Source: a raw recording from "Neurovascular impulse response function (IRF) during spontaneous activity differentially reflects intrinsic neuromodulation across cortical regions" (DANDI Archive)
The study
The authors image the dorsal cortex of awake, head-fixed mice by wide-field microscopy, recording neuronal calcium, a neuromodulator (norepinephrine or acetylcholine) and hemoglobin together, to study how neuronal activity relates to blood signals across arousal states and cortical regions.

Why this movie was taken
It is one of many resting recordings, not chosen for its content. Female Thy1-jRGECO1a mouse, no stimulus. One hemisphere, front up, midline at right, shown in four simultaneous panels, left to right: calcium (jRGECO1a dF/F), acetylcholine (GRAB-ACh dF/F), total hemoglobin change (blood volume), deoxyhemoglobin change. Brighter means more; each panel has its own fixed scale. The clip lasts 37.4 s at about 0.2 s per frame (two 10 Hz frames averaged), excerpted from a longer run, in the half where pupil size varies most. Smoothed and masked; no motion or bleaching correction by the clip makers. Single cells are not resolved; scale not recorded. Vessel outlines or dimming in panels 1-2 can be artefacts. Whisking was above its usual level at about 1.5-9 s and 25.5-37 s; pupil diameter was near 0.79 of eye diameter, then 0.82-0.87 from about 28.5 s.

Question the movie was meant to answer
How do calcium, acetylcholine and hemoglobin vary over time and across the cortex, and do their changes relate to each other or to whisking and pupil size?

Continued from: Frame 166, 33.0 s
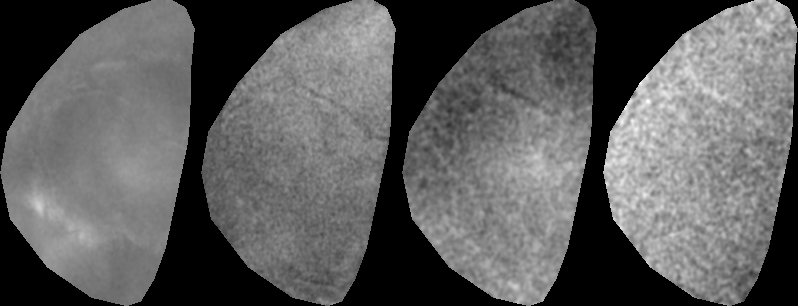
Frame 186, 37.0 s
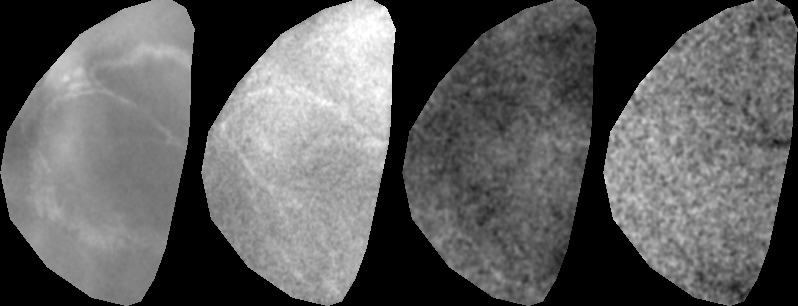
The cortex ends this interval much as in the earlier whisking bout: acetylcholine surges while blood is lost. Calcium moves from lateral and central foci at 33.2–34.4 s to a central-medial burst at 35.0 s, then to the surrounding ring. By 37.0 s frontal, probably motor, and anterolateral neurons fire strongly while central-medial cortex is quieter, plausibly whisking-related recruitment.

Deoxyhemoglobin first climbs to a brief peak at 35.2 s. Central-medial blood volume starts to rise by then and peaks at 35.8 s, about 0.8 s after the local burst, though other regions fill too. Deoxyhemoglobin plunges by 36.4 s, most frontally and medially, fitting washout. Volume then drops nearly everywhere by 37.0 s as deoxyhemoglobin rebounds, so oxygenated blood is lost, possibly through arousal-linked constriction.

Acetylcholine signal drops abruptly at 35.2 s, bottoms at 35.6 s, then rises, frontal first. That rise begins before frontal volume falls, so renewed release is plausible, but its steepest part, from 36.4 s, accompanies the blood loss. Bright vessel outlines show that hemoglobin also contributes. The oxygen-rich vessel at 36.4 s matches the calcium arc's thin medial end, strengthening that part's vascular explanation.

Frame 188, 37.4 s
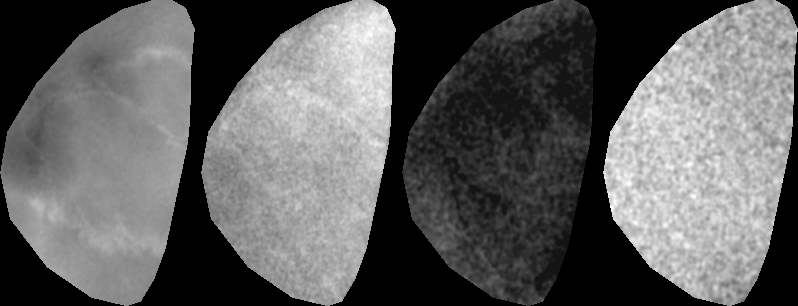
The vessels empty steeply across the hemisphere as the clip ends, strengthening the case for a widespread constricting influence during whisking. Blood volume falls fastest in medial and central cortex, which had held the most blood, and reaches its lowest level in frontal and anterolateral cortex, just where neurons were firing at 37.0 s. Deoxyhemoglobin climbs everywhere and erases the last oxygen-rich medial vessel, so oxygenated blood is being lost. Unlike the first bout, deoxyhemoglobin rises almost together with the volume loss. Any dilation driven by the anterior burst would probably need another few tenths of a second, beyond the clip.

Excitatory neurons shut down in sequence: lateral cortex quiets by 37.2 s while the anterolateral focus still fires, then that focus collapses by 37.4 s and a quiet spot appears beside the fading frontal strip. The posterior band stays active and central-medial cortex recovers, so recurrent inhibition or adaptation probably acts regionally.

Acetylcholine signal falls in frontal, anterolateral and lateral cortex, where calcium falls, but rises slightly medially, where calcium recovers. Absorption cannot explain the anterior fall, because blood loss deepens there; clearance, with some calcium-sensor crosstalk, is likelier.

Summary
In this awake cortex, excitatory neurons change state within tenths of a second, acetylcholine signal varies over larger areas, and vessels respond mostly over about a second. During the first whisking bout, anterior firing (1.6 s) gave way to medial and posterior activity; acetylcholine surged to 5.6 s, together with a brief calcium rise, while blood volume fell, and deoxyhemoglobin then rose. As whisking subsided, neurons alternated between large bursts and hemisphere-wide silences (8.8–20.8 s), and acetylcholine signal declined, then fluctuated. Posterior bursts at 20.6–21.0 and 22.0 s preceded the strongest filling (23.0 s) and deoxyhemoglobin washout (23.2–23.4 s), as expected if firing dilates arterioles.

When whisking returned, anterior neurons fired, then fell silent (25.0–26.0 s). Vessels refilled by 26.4 s amid widespread low calcium. From about 28.5 s, with the wider pupil and sustained whisking, calcium stayed above baseline and the deep silences ceased. Further washout came near 29.8–30.4 and 36.4 s. At 37.0–37.4 s blood volume collapsed with acetylcholine signal high, resembling the first bout. Local firing therefore probably shares vessel control with a broader, arousal-related influence, which was not measured here.

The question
The movie answers this partly. Calcium is regional and fast, acetylcholine signal and blood volume vary over broader areas, and deoxyhemoglobin is the most uniform. Calcium precedes blood volume best by 1.0–1.2 s, moderately in medial and posterior cortex (correlation about 0.5) but weakly in frontal and anterolateral cortex (0.13–0.25); the relation fails at 26.6 and 37.4 s. Deoxyhemoglobin falls about 0.4 s after volume rises.

Acetylcholine signal mirrors blood volume almost without delay (correlation −0.72) and also follows calcium (0.57 after removing linear trends). This inverse relation recurs in another clip of this mouse but not in two other animals, so hemoglobin absorption probably weighs heavily on the small sensor signal here. The 5.6 s pulse still looks partly real, because it began falling while volume was still dropping and exceeds plausible crosstalk.

Calcium is higher when whisking and pupil size are larger (about 0.5–0.6), and was also higher with whisking in the other clip of this mouse. After 28.6 s its average is about 2% above baseline and no area falls deeply silent, which fits the steadier, depolarised state known during arousal (PMC6063730). The first bout, without a wider pupil, did not show this, nor did the other clip show steadier calcium with whisking. Acetylcholine relates to whisking more loosely and later; it is low at 26.6 s despite whisking. Blood volume shows no simple relation to either. Two bouts cannot establish correlation or cause.

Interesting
1. Blood loss accompanies high acetylcholine signal late in both bouts (5.4, 37.4 s). Norepinephrine-driven constriction could override local dilation; pupil-linked shared blood fluctuations are known in visual cortex (PMC4922613). Confidence is moderate for the pattern, low for the cause, because blood loss also inflates the sensor. Test by imaging norepinephrine and arteriole diameter across many bouts, with adrenergic blockade and absorption correction.

2. The same anterolateral arc, frontal strip and posterior band are active at 0.0 or 30.4 s and silent at 26.6 s. They form a fixed map that reappears in another clip of this mouse, and most of it does not lie over visible vessels, except the thin medial end. The map swings with the hemisphere average, only more strongly, so it may mark a functional or expression border that amplifies shared activity rather than a separate unit. Confidence is moderate for the fixed map, low for its meaning. Test with sensory mapping, a calcium-insensitive fluorophore and two-photon imaging.

3. Two posterior bursts about 1.2 s apart precede the largest filling, suggesting that vessel responses add up. Confidence is moderate that they contributed, low that they simply add, because the second burst covered over twice the area. Test with paired optogenetic pulses at varied intervals, comparing the response with the sum of single pulses.

